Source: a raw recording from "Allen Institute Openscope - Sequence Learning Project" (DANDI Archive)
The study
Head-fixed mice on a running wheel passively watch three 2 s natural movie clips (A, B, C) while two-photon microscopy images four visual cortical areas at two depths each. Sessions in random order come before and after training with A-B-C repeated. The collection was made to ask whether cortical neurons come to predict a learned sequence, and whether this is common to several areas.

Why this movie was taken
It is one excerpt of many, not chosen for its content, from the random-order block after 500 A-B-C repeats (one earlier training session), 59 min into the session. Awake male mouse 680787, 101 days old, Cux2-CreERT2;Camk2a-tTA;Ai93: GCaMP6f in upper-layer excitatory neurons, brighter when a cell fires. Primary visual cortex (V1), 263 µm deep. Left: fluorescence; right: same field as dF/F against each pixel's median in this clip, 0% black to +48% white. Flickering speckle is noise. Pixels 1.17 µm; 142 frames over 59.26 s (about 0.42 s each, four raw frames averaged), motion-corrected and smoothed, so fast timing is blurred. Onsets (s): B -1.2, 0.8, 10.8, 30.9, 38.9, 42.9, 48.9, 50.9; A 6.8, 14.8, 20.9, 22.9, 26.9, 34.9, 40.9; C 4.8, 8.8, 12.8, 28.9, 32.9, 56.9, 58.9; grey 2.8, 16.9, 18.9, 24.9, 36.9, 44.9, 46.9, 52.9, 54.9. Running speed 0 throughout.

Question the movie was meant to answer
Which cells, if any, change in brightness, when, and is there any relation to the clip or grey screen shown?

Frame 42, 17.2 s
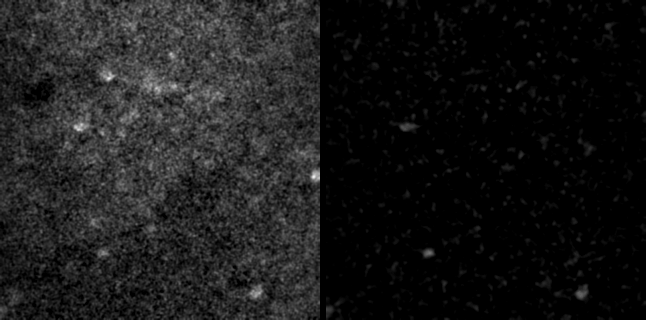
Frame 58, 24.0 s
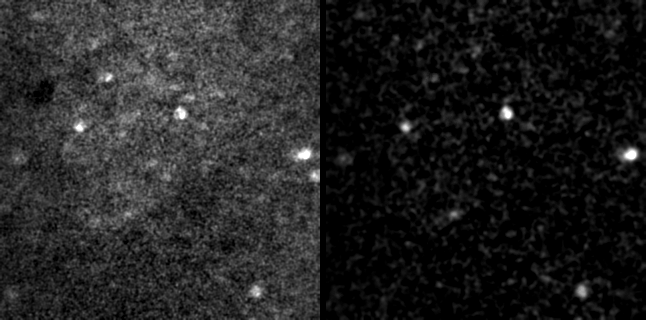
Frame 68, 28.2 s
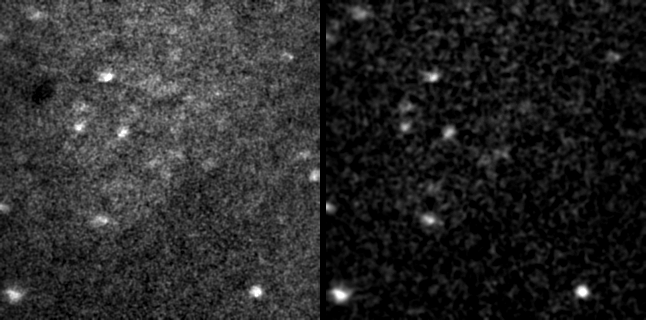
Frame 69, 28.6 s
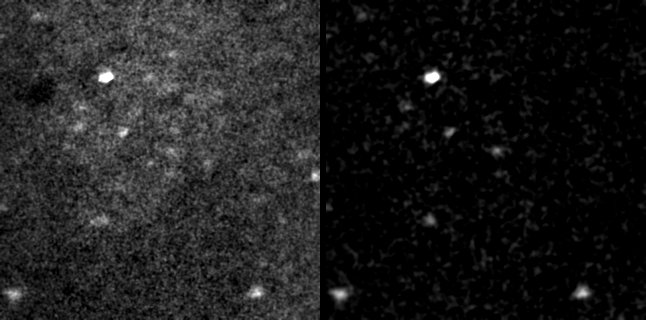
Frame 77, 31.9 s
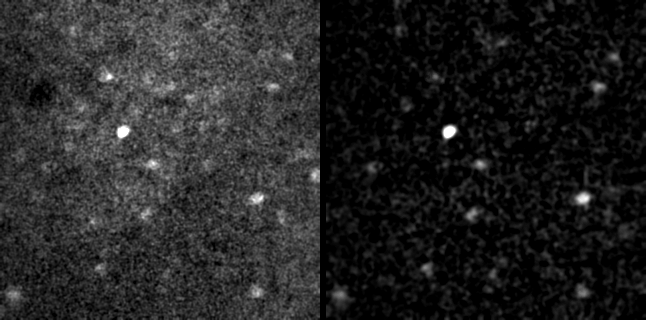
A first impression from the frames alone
The same three-cell group lights up at the same phase of both C clips that follow B, the trained order. Seen: at 13.4 s (0.6 s into C) and 33.6 s (0.7 s into C) nearly the same picture appears: upper-middle soma brightest or among the brightest, upper-left and left-hand cells weaker, at matching positions. These are the only two C clips in this excerpt preceded by B. The full trio is not evident in displayed frames or notes for C after A, grey or C, although single members can be active. The notes missed this match. Caution: the same three are co-active at 24.0-25.2 s (A after A, then grey), and the upper-middle cell also fired in B at 11.8 s, so it may be a recurring internal ensemble. Inference: a B-to-C transition response is possible, but two cases prove nothing.

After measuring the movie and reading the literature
Three-cell match across two clips is probably chance
Three visual-cortex cells brightened together about 0.7 s into both C clips that came after B, but they also did so, more weakly, in a C clip after A and repeatedly in A clips, so the match does not show that the brain recognised the learned B-to-C step.

The claim needs the trio to respond to C only after B. That came out against it: in the C clip at 8.8 s, after A, all three cells are up together at 9.67 s, 0.87 s into C (30/15/15%, weakest member 3.4-4.0 SD depending on outline placement). The other tests it needs (full block, pre-training block, C matched for time since grey) cannot be run on this excerpt.

What the reader saw is nonetheless there. At 13.4 and 33.6 s, in 2 of 2 C clips after B, the trio is at 25/24/38% and 35/29/35% over noise near 4%, stronger than in the other four C clips (6.5 and 7.6 SD against at most 4.0). The difference is graded.

The cells do not start together. UM turns on inside C both times, but L is rising by the end of the second B and UL is active through both B clips. Only two of UM's 13 onsets fall in C after B. The trio also co-fires in A and across A to grey: 5 to 9 of 29 trials contain it, depending on threshold and outline, about 6-8 times the rate for independent cells at 4 SD.

Both C clips also sit in the same six-item run, A-C-B-C-A-grey, and are the only C clips at least four clips after grey. Previous clip, longer context and time since grey cannot be separated. Six C clips cannot give a label-permutation p below 1/15. Trios shared by just two C clips are common: 66 for the two after A, 42 for a pair with different predecessors, 1 for the pair after B (3 SD).

Three results favour the reader. Shifting the trio as a unit rarely reproduces the match (3 of 142, post hoc). The two population patterns are the most alike of 378 pairs (r 0.70; 0.60 without the trio). With the trio kept, that survives decay subtraction (0.55-0.67). Without it, the match is already 0.61 before C begins and falls to 0.32-0.46.

Two days later the same field shows no trio response in 3 C-after-B clips, but the strong B cell is silent as well, so that says little.

Four-frame averaging hides onset differences up to about 0.4 s. Conclusion (inference): coincidence of phase among partly correlated cells, with ordinary stimulus history next. The nearest trained-sequence study found little order-violation signal in V1 (PMC10849505). A learned response is about 3% likely.

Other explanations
1. Ordinary stimulus history (previous clip, or the whole A-C-B context), no learning; about 20%. For: graded, stronger response in 2 of 2 C after B; known in V1. Against: n = 2, contexts not separable, same trio in A.
2. C- and A-responsive cells scaled by time since grey or state; about 7%. For: trio mean across C clips at positions 5, 4, 3, 2, 1, 1 since grey is 24.8, 21.0, 15.9, 21.5, 0.9, 0.5. Against: at position 2 the mean comes almost only from UL.
3. Learned B-to-C response; about 3%. For: order matches training. Against: C@8.8 after A, A clips, no pre-training comparison, no repeat in 3 C-after-B clips two days later (weak).
4. Leftover calcium from B; about 1% for the trio (UM rises within C); a large part of the wider population match.
5. Artefact; below 1% for the brightening itself. Four-frame averaging (0.42 s) and smoothing could make onsets up to about 0.4 s apart look simultaneous, and make the 0.6/0.7 s phases look closer than they are; the excerpt leaves only two cases; the display clips near +50%, affecting UL at 28.6-30.3 s but not frames 33 and 81. Mean field was steady, 1014-1041 over frames 30-36.

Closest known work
Nearest: PMC10849505 (opened passages), mouse V1 layer 2/3 two-photon, trained ABCD gratings. Same: trained order, same layer. Differs: gratings, many trials; little evidence of prediction errors for unexpected order, elevated activity at omissions. What would be left as new is a response specific to a trained natural-clip transition, which is not shown here.
PMC2785877 (opened passages): cat V1 carries information on the current and the preceding stimulus, including sequence-specific information. Differs: electrodes, letters, 100 ms scale.
PMC2860500 (opened passages): response to an image depends on the previous image; areas 17/18 population rate.
PMC8376248 (opened passages): recurring ensembles in mouse visual cortex layer 2/3; under half of neurons stay active across two sessions.
PMC8397766 (opened passages) and PMC8397750 (opened passages): natural-movie responses in mouse V1 change across sessions.
PMC12803279 (opened passages): global against local context in V1 oddball sequences.

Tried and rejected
Exclusivity to C after B: rejected; my first draft missed the 9.67 s case because it averaged over the window and used one outline placement. Whole-population similarity as separate evidence: rejected, present before C starts and weakened by decay subtraction, though not when the trio is kept. Cross-day absence as refutation: rejected, the B cell is silent too. Same-against-different predecessor over five movies: higher in 3 of 5, uncorrected for carry-over. Display, drift or noise as the source of the brightening: rejected. One script failed on an empty window, rerun in a check.

